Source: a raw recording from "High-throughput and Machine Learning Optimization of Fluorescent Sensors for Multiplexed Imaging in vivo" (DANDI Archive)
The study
The project optimizes genetically encoded calcium indicators and asks how well they report neuronal activity in vivo. Neurons in the primary visual cortex of living mice expressed one green or red sensor and were filmed by two-photon microscopy; red-sensor mice were shown drifting gratings.

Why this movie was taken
It is one of many recordings across sensors, mice and fields, not chosen for what it shows and possibly uneventful. Mouse C3 (about P90), imaging site 2, field 2; red sensor jRCaMP1b, brighter as calcium rises with firing; excitation 1100 nm. Left: fluorescence in gray. Right: dF/F of the same field, from -3.1% (black) to +10.6% (white), against each pixel's 25th percentile in this clip, so it is not a pre-stimulus baseline; fine flickering grain is noise. The clip runs 0 to 59.6 s, 150 frames 0.4 s apart, each averaging 12 raw frames (2531-4330 of 9640, 30 Hz). Averaging, plus smoothing and a 3-frame running mean on the right, blurs fast events. Motion and bleaching are not corrected. Grating times and directions, scale and depth are not given; the picture may be rotated or mirrored.

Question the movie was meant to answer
What fluorescence changes, if any, does jRCaMP1b report in this field during grating presentation, and where and when?

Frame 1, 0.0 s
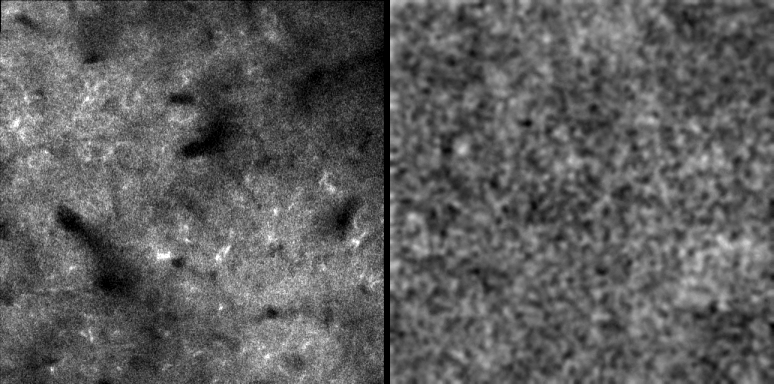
In this patch of mouse primary visual cortex, neuronal cell bodies sit in a dense felt of axons and dendrites. Diffuse jRCaMP1b signal from this neuropil dominates the field. Cell bodies show only as faint rings, because a nuclear export signal keeps the sensor in the cytoplasm and leaves the nucleus dark (PMC4846379). Blood vessels, which carry no sensor, probably account for the elongated dark gaps and absorbing shadows. The small bright specks and short streaks are probably strongly labelled processes or autofluorescent deposits; lysosomal sensor puncta were found with jRGECO1a but not with jRCaMP1b (PMC4846379). Resting brightness alone does not show that they are active.

When a neuron fires, calcium enters through voltage-gated channels, binds the sensor's calmodulin domain and raises its fluorescence; pumps and buffers then clear the calcium. In mouse visual cortex, jRCaMP1b signals took about 0.5 s to halve after a grating ended (PMC4846379), so the sensor blurs spike trains. Many mouse V1 neurons prefer particular grating directions, so a grating could recruit scattered cells, while mixed inputs could raise the neuropil together.

The neuropil is probably already active at the start. Its dF/F averages about 2% above the 25th-percentile level across the field, more near the right-hand vessel and less in the lower right corner. No cell body or process stands out securely, and a single frame cannot separate activity from a steady offset.

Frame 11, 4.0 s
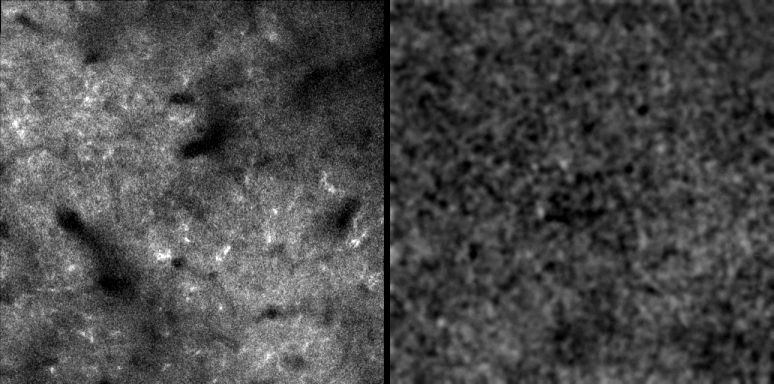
The neuropil probably went through a brief, shared calcium rise that then cleared. jRCaMP1b dF/F climbs from about 2% to 3.5% across almost the whole field by 1.2 s, is still high near 2 s, then falls to its 25th-percentile level by 4.0 s. Many axons and dendrites driven together could produce this, with calcium clearance and the sensor's own kinetics setting the decay. The central vessel's shadow rises less than the surrounding tissue, which fits a signal from labelled processes. The reversal rules out bleaching alone, and the tissue holds its position throughout, so movement is an unlikely cause.

The decline is uneven: neuropil at the lower left and lower right stays slightly raised until about 3.2 s. Compact spots in the upper-left neuropil and to the left of the diagonal vessel stand out near 2 s and fade, and a weaker one left of the right-hand vessel is raised from 0.4 to 1.6 s. They may be active processes or small cell bodies.

Grating times are not given. Published tests of this sensor alternated 4 s of gray with 4 s of grating (PMC4846379). If this recording kept that schedule from its first raw frame, a grating ended near 3.5 s, which would fit the fall, but spontaneous activity remains possible.

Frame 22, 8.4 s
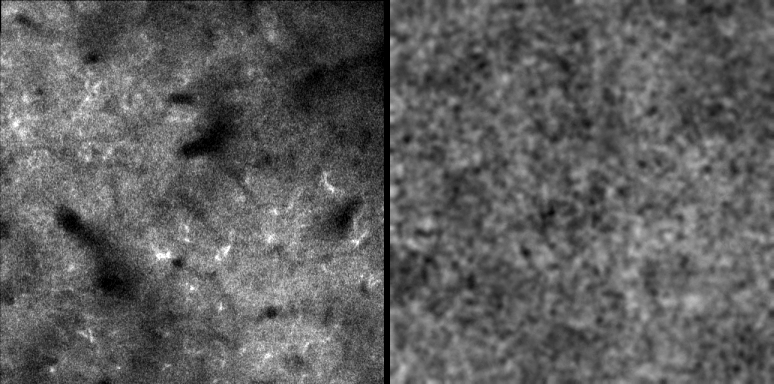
The neuropil probably finished clearing calcium from the first rise and then entered a second shared rise. jRCaMP1b dF/F sinks to about 1% below the 25th-percentile level at 4.8–5.6 s, lifts slightly across most of the field by 6.4 s, holds roughly level through 7.6 s, and climbs to about 2% by 8.4 s. The small early step and the main climb probably reflect separate volleys of input. On the published 4 s gray, 4 s grating schedule (PMC4846379), the step would fall in the gray period and be spontaneous, while the main climb would follow a grating onset near 7.5 s.

The rise is slightly uneven. Neuropil below the right-hand vessel is among the brightest at 8.4 s, while a patch between the central and diagonal vessels lags from 6.4 s onward. Different local inputs could explain this, but so could changing blood absorption; the tissue does not measurably move. No cell body yet shows a distinct transient, and the bright specks stay steady.

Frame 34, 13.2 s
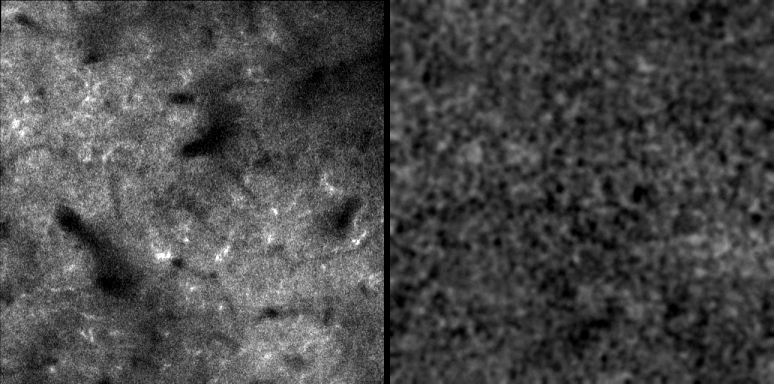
The second shared rise probably lasted longer than the first and then cleared. Neuropil jRCaMP1b dF/F stays raised from 8.4 to 11.6 s with two peaks, about 3% near 8.8 s and 2.6% near 11.2 s, then falls across most of the field by 12.4 s and is lower still at 13.2 s, as if sustained input had stopped. Neuropil below the right-hand vessel decays last.

Localized activity now stands out. One compact structure above the diagonal vessel lies over a ring-shaped outline, so it is probably a cell body. It begins to brighten at 10.8 s, peaks near 12.0 s at roughly 15% above its surroundings, and is nearly gone by 13.2 s. It keeps rising while the neuropil starts to fall, so it is not just the shared change. A weaker upper-right spot is visible from 11.6 s and fades. Two brief spots near 9.2 s, one left of the diagonal vessel and one between it and the central vessel, are gone by about 10.0 s and may be separate cells or processes answering the start of the rise.

The tissue stays in register and equally sharp, so the dimming is unlikely to come from movement or focus.

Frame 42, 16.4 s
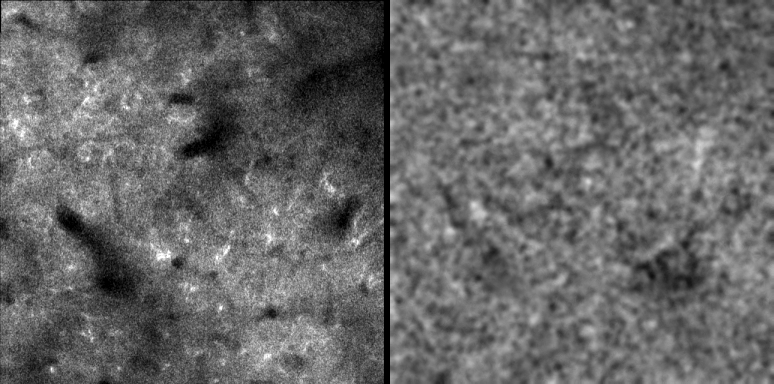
The neuropil stayed near its low level for about two seconds and then probably entered a third shared calcium rise. jRCaMP1b dF/F is lowest near 14.0 s, creeps up slightly by 15.2 s with a slow residue toward the right-hand vessel, then climbs to about 1.6% at 16.0 s and 2.8% at 16.4 s across most of the field. That fits renewed input to many axons and dendrites; its onset comes about eight seconds after the previous main climb.

A vertical streak above the right-hand vessel brightens at 16.0–16.4 s over a bright process and may be an active dendrite. A compact spot beside the tip of the diagonal vessel stands out by 16.4 s and may be a firing cell or process. The diagonal vessel appears as a dark outline in dF/F, as expected if labelled tissue brightens around a lumen without sensor.

Neuropil below and to the left of the right-hand vessel fails to rise and stands out as a dark patch about 2% below the rest of the field. The tissue stays in register to within about a quarter of a pixel, so displacement is unlikely. Weaker local input is possible, as is extra absorption by a vessel outside the focal plane.

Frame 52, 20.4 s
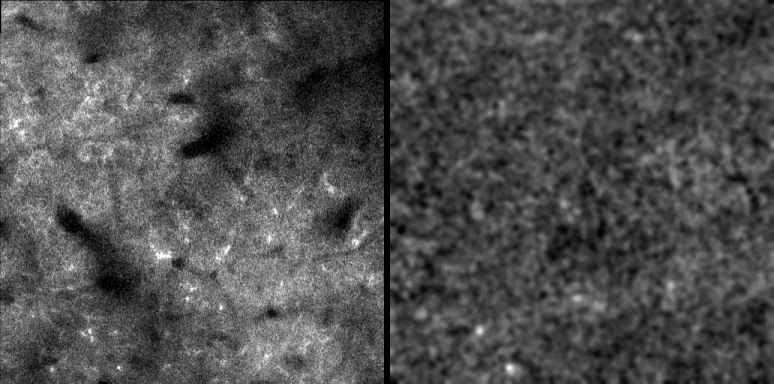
The third shared calcium rise probably peaked and cleared in two stages. Neuropil jRCaMP1b dF/F reaches about 4% at 16.8–17.6 s, drops by 18.4 s, recovers slightly to 2.6% at 19.2–19.6 s, then falls to near its low level by 20.4 s. The second hump may reflect a smaller late volley of input. Neuropil above and beside the right-hand vessel again clears last.

Compact structures light up at different times, as expected if separate cells or processes fire independently. One in the upper-left neuropil is bright at 17.2–17.6 s; another, left of the diagonal vessel, peaks near 18.4 s while the neuropil is falling, at the place of a brief spot near 9.2 s. The spot beside the tip of that vessel fades by 18.4 s, then flares in the same place at 19.2–20.0 s, so it probably fired twice. Two spots near the lower left, both over bright specks, appear at 20.0–20.4 s, so these specks are probably active processes.

The dark patch below and left of the right-hand vessel fills in by 19.2 s as the neuropil falls. It behaved like a passing deficit during the rise, from weaker local input or extra blood absorption.

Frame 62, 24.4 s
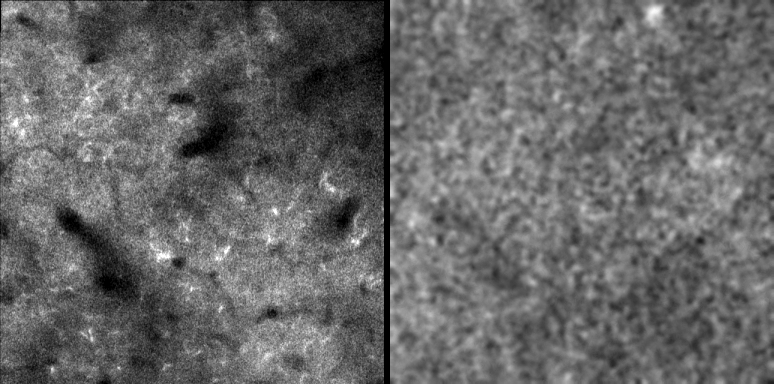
The neuropil probably finished clearing calcium from the third rise, rested for about three seconds, then entered a fourth shared rise. jRCaMP1b dF/F falls to its trough by 21.2–21.6 s. It lifts slightly at 22.4 s, perhaps from a weak spontaneous volley, sinks again, then jumps by about 3% across nearly the whole field between 23.6 and 24.4 s. Such a fast, broad onset fits many axons and dendrites being driven together. The left-hand neuropil and a patch above the right-hand vessel rise most, while the diagonal vessel and lower-right neuropil lag. The main climbs now begin near 8, 16 and 24 s, evenly spaced, which favours repeated stimulation such as gratings.

One lower-left spot from 20.4 s fades, then flares again at 23.2 s over the same bright speck, suggesting a repeatedly active process. A curved streak beside the diagonal vessel at 22.4 s fades by 23.6 s and may be another briefly active process. A compact spot near the upper right edge stands out at 24.4 s and may be a responding cell or process.

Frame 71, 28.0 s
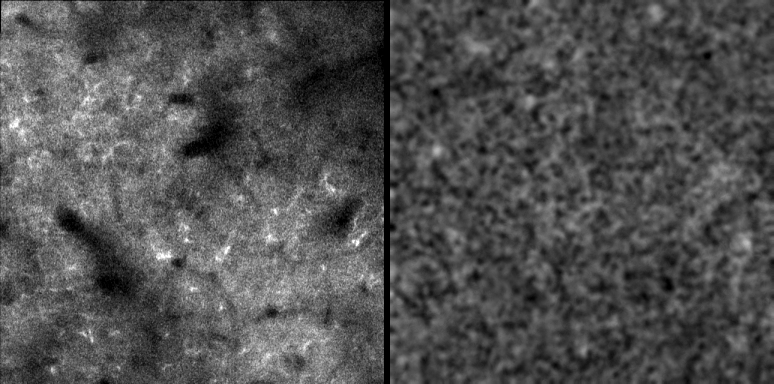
The fourth shared calcium rise probably peaked twice and then cleared. Neuropil jRCaMP1b dF/F is highest at 24.8–25.2 s, about 4.2%, dips to 3.3% near 26.0 s, recovers to 3.7% at 26.8 s, then drops field-wide by 28.0 s. Continuing input probably held it up for those two seconds. The lower-right neuropil stays one to two percent below the rest, in the area that lagged in the third rise.

Compact structures follow their own time courses, as separately firing cells or processes would. The upper-right spot peaks near 25.2 s at roughly 13% above its surroundings and fades gradually to about 28 s, a plausible transient with continued firing. A spot left of the small central vessel emerges by 25.6 s and peaks near 27.2 s, while a pair in the left-hand neuropil appears at 26.4 s and is strong at 26.8–27.2 s; all are faint at 28.0 s. Their late onset, within the second hump, favours local activity.

A spot on the left flank of the diagonal vessel is raised from about 24.8 to 27.6 s. The vessel edges do not move measurably, so this is probably also an active cell or process, and the final drop is unlikely to be a movement effect.

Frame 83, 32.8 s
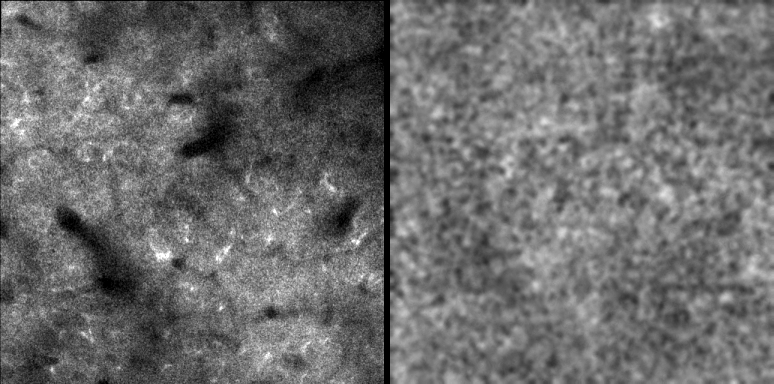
The neuropil probably finished clearing calcium from the fourth rise, rested, then entered a fifth shared rise. jRCaMP1b dF/F falls again by 28.8 s, including the residue around the right-hand vessel, stays nearly 1% below its 25th-percentile level to 31.6 s, lifts by 32.0 s and jumps by about 3% across nearly the whole field by 32.8 s, as if many axons and dendrites were driven together.

The main climbs begin near 8, 16, 24 and 32 s. Other recordings from this mouse keep the same eight-second timing counted from the start of each recording, as the published 4 s gray, 4 s grating schedule would produce (PMC4846379). An internal rhythm would not be expected to restart with each recording, so gratings are the likely drive.

A compact spot near the upper-right edge brightens at 32.8 s. It lies beside, not on, the place where one peaked near 25 s, so it is probably a neighbouring cell or process. Neuropil beside the diagonal vessel rises less.

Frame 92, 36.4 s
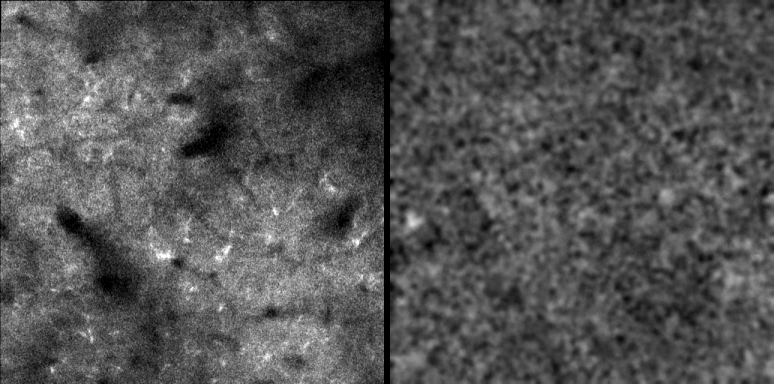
The fifth shared calcium rise probably peaked and then cleared. Neuropil jRCaMP1b dF/F is highest at 33.2–33.6 s, about 4.3%, declines steadily to 2.7% at 35.2 s, then drops to 1% by 36.4 s, as if input to many axons and dendrites had tapered off. Neuropil below the right-hand vessel again keeps a residue.

A compact, rounded structure left of that vessel gives one of the clearest local responses so far: it is raised by 32.8 s, strong from 33.2 to 35.2 s, and fading through 36.4 s. Its fixed position and outlasting signal favour a firing cell body or process cluster. It lies exactly where a weaker spot lit at 0.4–1.6 s, so the same structure probably responded four cycles apart. A weaker neighbour fades earlier, and the upper-right spot fades by 34.4 s. Another, left of the diagonal vessel's tip, stands out only from about 35 s and persists as the neuropil falls, suggesting separately timed activity.

The patch below and left of the right-hand vessel again lags during the rise, by about 2% near 35.2 s, then mostly evens out. It is the same place as in the third rise. The vessels keep their outlines, so weaker local input or absorption by an out-of-plane vessel explains it better than displacement.

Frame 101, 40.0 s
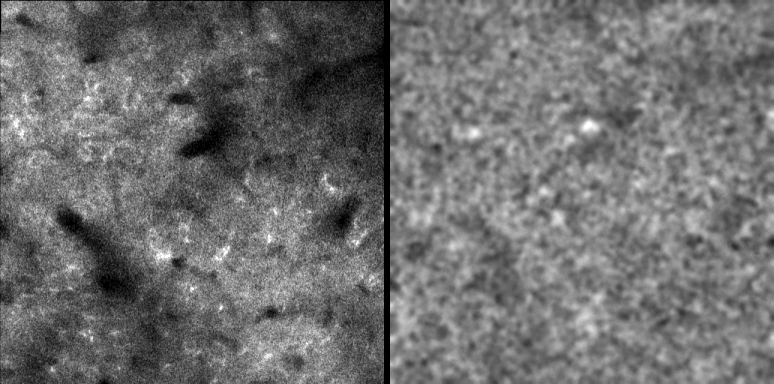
The neuropil probably finished clearing calcium from the fifth rise, crept upward, then began a sixth shared rise. jRCaMP1b dF/F reaches its trough at 36.8–37.2 s, still about 0.5% above the 25th-percentile level, rises slowly to 1.8% by 39.2 s, then climbs to 3.7% across nearly the whole field by 40.0 s. The slow ramp comes before the eight-second beat and is probably spontaneous; the fast climb keeps that beat, as a grating would. The region around the diagonal vessel again rises less.

The rounded structure left of the right-hand vessel and the one beside the diagonal vessel's tip both fade out by about 37 s, completing plausible transients. A new compact spot above the fine lower-right vessel jumps up at 38.8 s by roughly 13% and decays within about a second, as a single burst of firing would. Its onset before the shared climb suggests independent activity in a cell or process.

At 40.0 s a left-hand spot may be responding. The brighter one borders the central vessel, with a dark patch beside it, and the tissue there shifts very slightly at that moment, so local vessel-wall movement could produce it.

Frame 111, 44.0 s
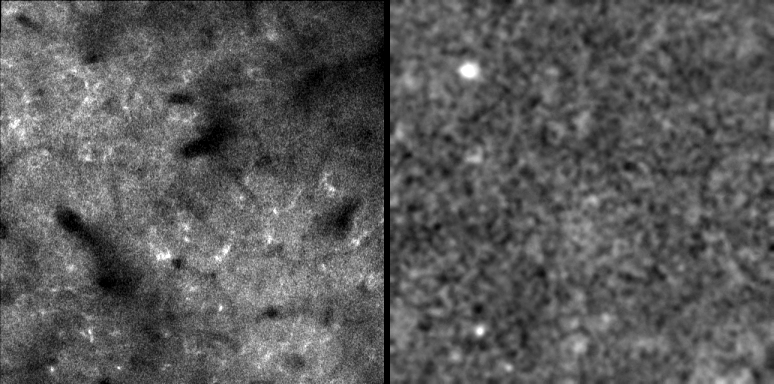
The sixth shared calcium rise probably peaked high and was held up longer than the fifth. Neuropil jRCaMP1b dF/F reaches 4.9% at 40.8 s, eases to 3.7% by 42.0 s, holds near 3.3–3.5% until 43.2 s, then falls to 1.6% by 44.0 s, as if input continued and then stopped. Neuropil along the lower edge is strongest late, peaking near 42.4 s when the rest is already declining, so input or clearance there may differ.

Several compact structures brighten with the peak, as if the same volley recruited separate cells or processes. Those left of the central and right-hand vessels and near the lower edge stand out at 40.8–41.2 s, then fade. The spot bordering the central vessel is gone by 41.2 s, so it remains doubtful.

The strongest structure, in the upper-left neuropil, jumps about 20% above its surroundings at 40.8 s, decays to about 5% by 43.2 s, then recovers to 17% at 44.0 s while the neuropil keeps falling. That suggests renewed firing in a cell or process. A lower-left spot over a bright speck also flares at 43.6–44.0 s, at the place that lit near 20.4 s, again as the shared signal fell.

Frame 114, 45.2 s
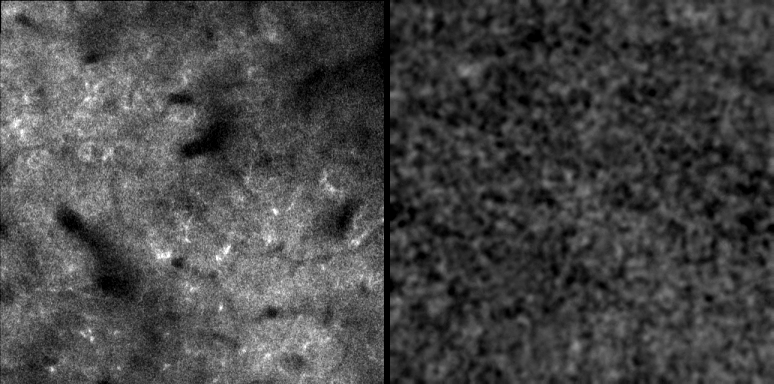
The neuropil probably finished clearing calcium from the sixth shared rise. jRCaMP1b dF/F sinks steadily across the field from 44.0 s to about its 25th-percentile level or slightly below at 45.2 s. Neuropil along the lower edge still keeps a slight residue.

The upper-left structure now completes its second transient: it exceeds the display range at 44.0 s, weakens from 44.4 s, is faint by 44.8 s and leaves only a trace at 45.2 s. That graded decay in one place fits firing that stopped, with calcium clearance and slow sensor kinetics setting the tail. The lower-left spot decays in a similar graded way and is nearly gone by 45.2 s, so it is probably a true transient in a process rather than a flicker.

A weak signal above the diagonal vessel also fades, over a ring-shaped outline. The ring is probably a cell body with sensor excluded from its nucleus, in the same place as the cell that lit near 12 s. No focus change accompanies these fades, so falling calcium is the simpler explanation.

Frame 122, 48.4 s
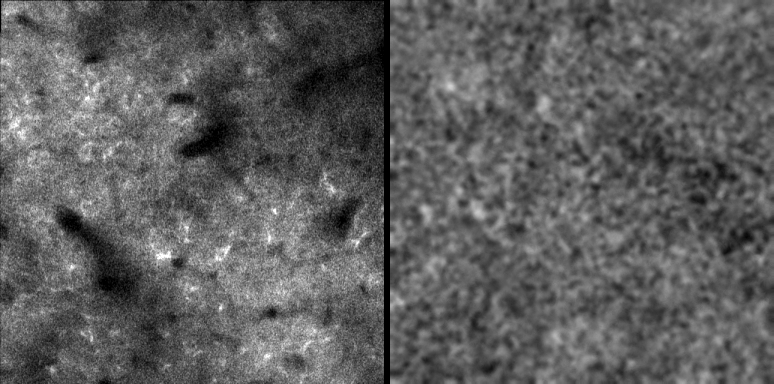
The neuropil probably rested at low calcium for about two seconds, then entered a seventh shared rise. jRCaMP1b dF/F stays slightly below its 25th-percentile level from 45.2 to 47.6 s, apart from a faint residue along the lower edge, then climbs across most of the field at 48.0 s and to 2% at 48.4 s. This onset continues the eight-second rhythm, as repeated gratings would.

The left-hand neuropil rises most, while a band running toward the right-hand vessel lags, although neuropil around that vessel often held its signal longest before. Weaker local input is possible, as is extra absorption by blood; the vessel does not measurably move or change width.

Weak spots appear in the upper-left neuropil and left of the small central vessel, perhaps newly recruited cells or processes. Two others flank the diagonal vessel's tip. One of these lies where a spot lit during the third rise, four cycles earlier, so it is probably the same cell or process responding again.

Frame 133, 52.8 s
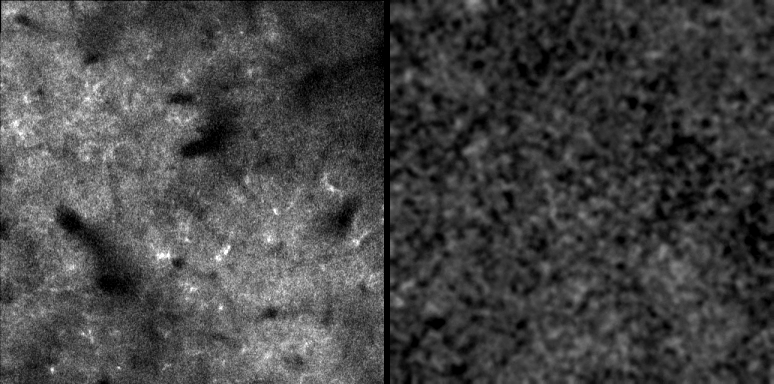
The seventh shared calcium rise probably peaked and then cleared. Neuropil jRCaMP1b dF/F is highest at 49.2–49.6 s, about 3.4%, drops across the field by 50.4 s, shows a small second hump near 51.6 s, then sinks below its 25th-percentile level over much of the field by 52.8 s. Neuropil toward the lower edge again clears last, as after the sixth rise.

Several compact structures respond with the peak, as if the same volley recruited separate cells or processes. The upper-left one is strong at 49.2–50.0 s and gone by 51.2 s; it is in the same place as the structure active near 41–44 s, so probably the same. The one left of the small central vessel lasts to about 50.4 s. A third, over the ring-shaped outline above the diagonal vessel, brightens at 48.8–49.2 s, fades, then returns briefly at 52.0 s as the neuropil declines, which suggests renewed firing in a cell body.

The tissue keeps its position and sharpness, so the final drop is probably calcium clearance.

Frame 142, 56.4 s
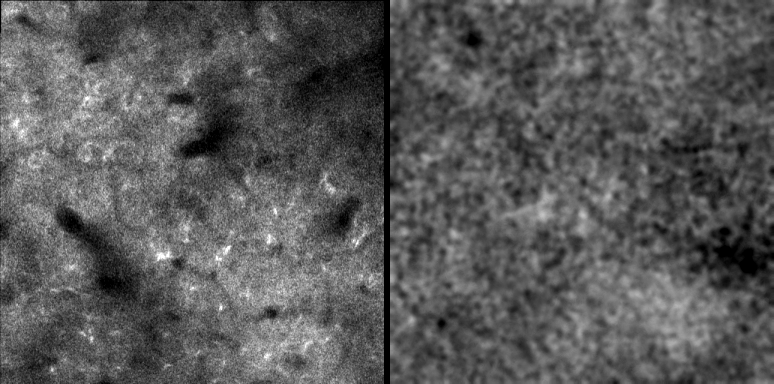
The neuropil probably rested at low calcium for about three seconds, then entered an eighth shared rise. jRCaMP1b dF/F stays at or below its 25th-percentile level over most of the field to 55.6 s, lifts by 56.0 s and climbs to about 1.5% by 56.4 s. This onset again keeps the eight-second rhythm, as repeated gratings would.

A small diffuse patch in the upper-left neuropil brightens at 53.6–54.4 s, most at 54.0 s, then fades during the rest period, suggesting local activity independent of the shared volleys.

Neuropil toward the lower right keeps a slight residue and rises most, while tissue around and below the right-hand vessel darkens abruptly near 54 s and by 55.2 s is about 3% below the rest of the field. It lifts with the shared rise but keeps that deficit. The vessel in the focal plane does not widen and the tissue does not shift, so absorption by a dilated vessel above the plane is a plausible guess; reduced local activity is another. A faint streak right of the diagonal vessel's tip at 56.4 s may be an active process.

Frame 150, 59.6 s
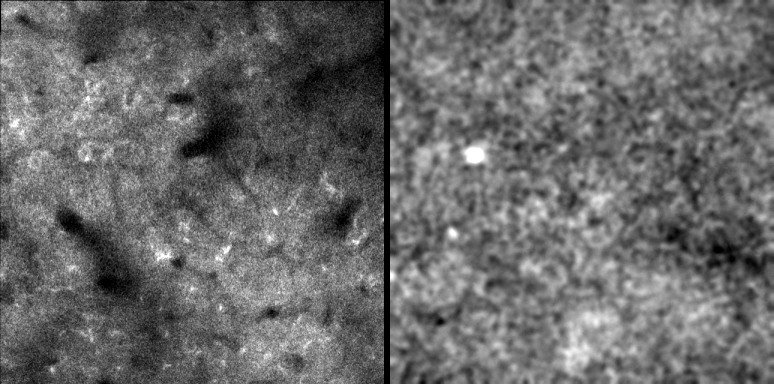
The eighth shared calcium rise probably peaked, dipped and was renewed. Neuropil jRCaMP1b dF/F reaches 3.2% at 56.8–57.2 s, falls to 2.0% at 58.0 s, then climbs back to 3.2% across nearly the whole field by 59.6 s. A second volley of input probably drove this, as in the two-peaked earlier rises, so the neuropil has not cleared when the clip ends.

A cell body above the diagonal vessel probably began to fire during the dip. Its signal is hinted at by 58.0 s, clear at 58.4 s and beyond the display range at 59.2–59.6 s, over one of the ring-shaped outlines. It is in the same place as the cell that peaked near 12 s and flickered near 52 s, so one cell probably fires late in some cycles. On the published 4 s schedule (PMC4846379) the grating would still be on until about 59.5 s, so this is late firing rather than a response to stimulus offset. The clip ends before it decays.

A spot on the left flank of the diagonal vessel is raised near 57 s, dips, and returns by 58.4 s, and the upper-right spot is raised from about 56.8 to 58.4 s. Both lie where spots lit in the fourth rise, four cycles earlier. The streak nearby faded by 57.6 s. Tissue below the right-hand vessel stays about 3% below the rest.

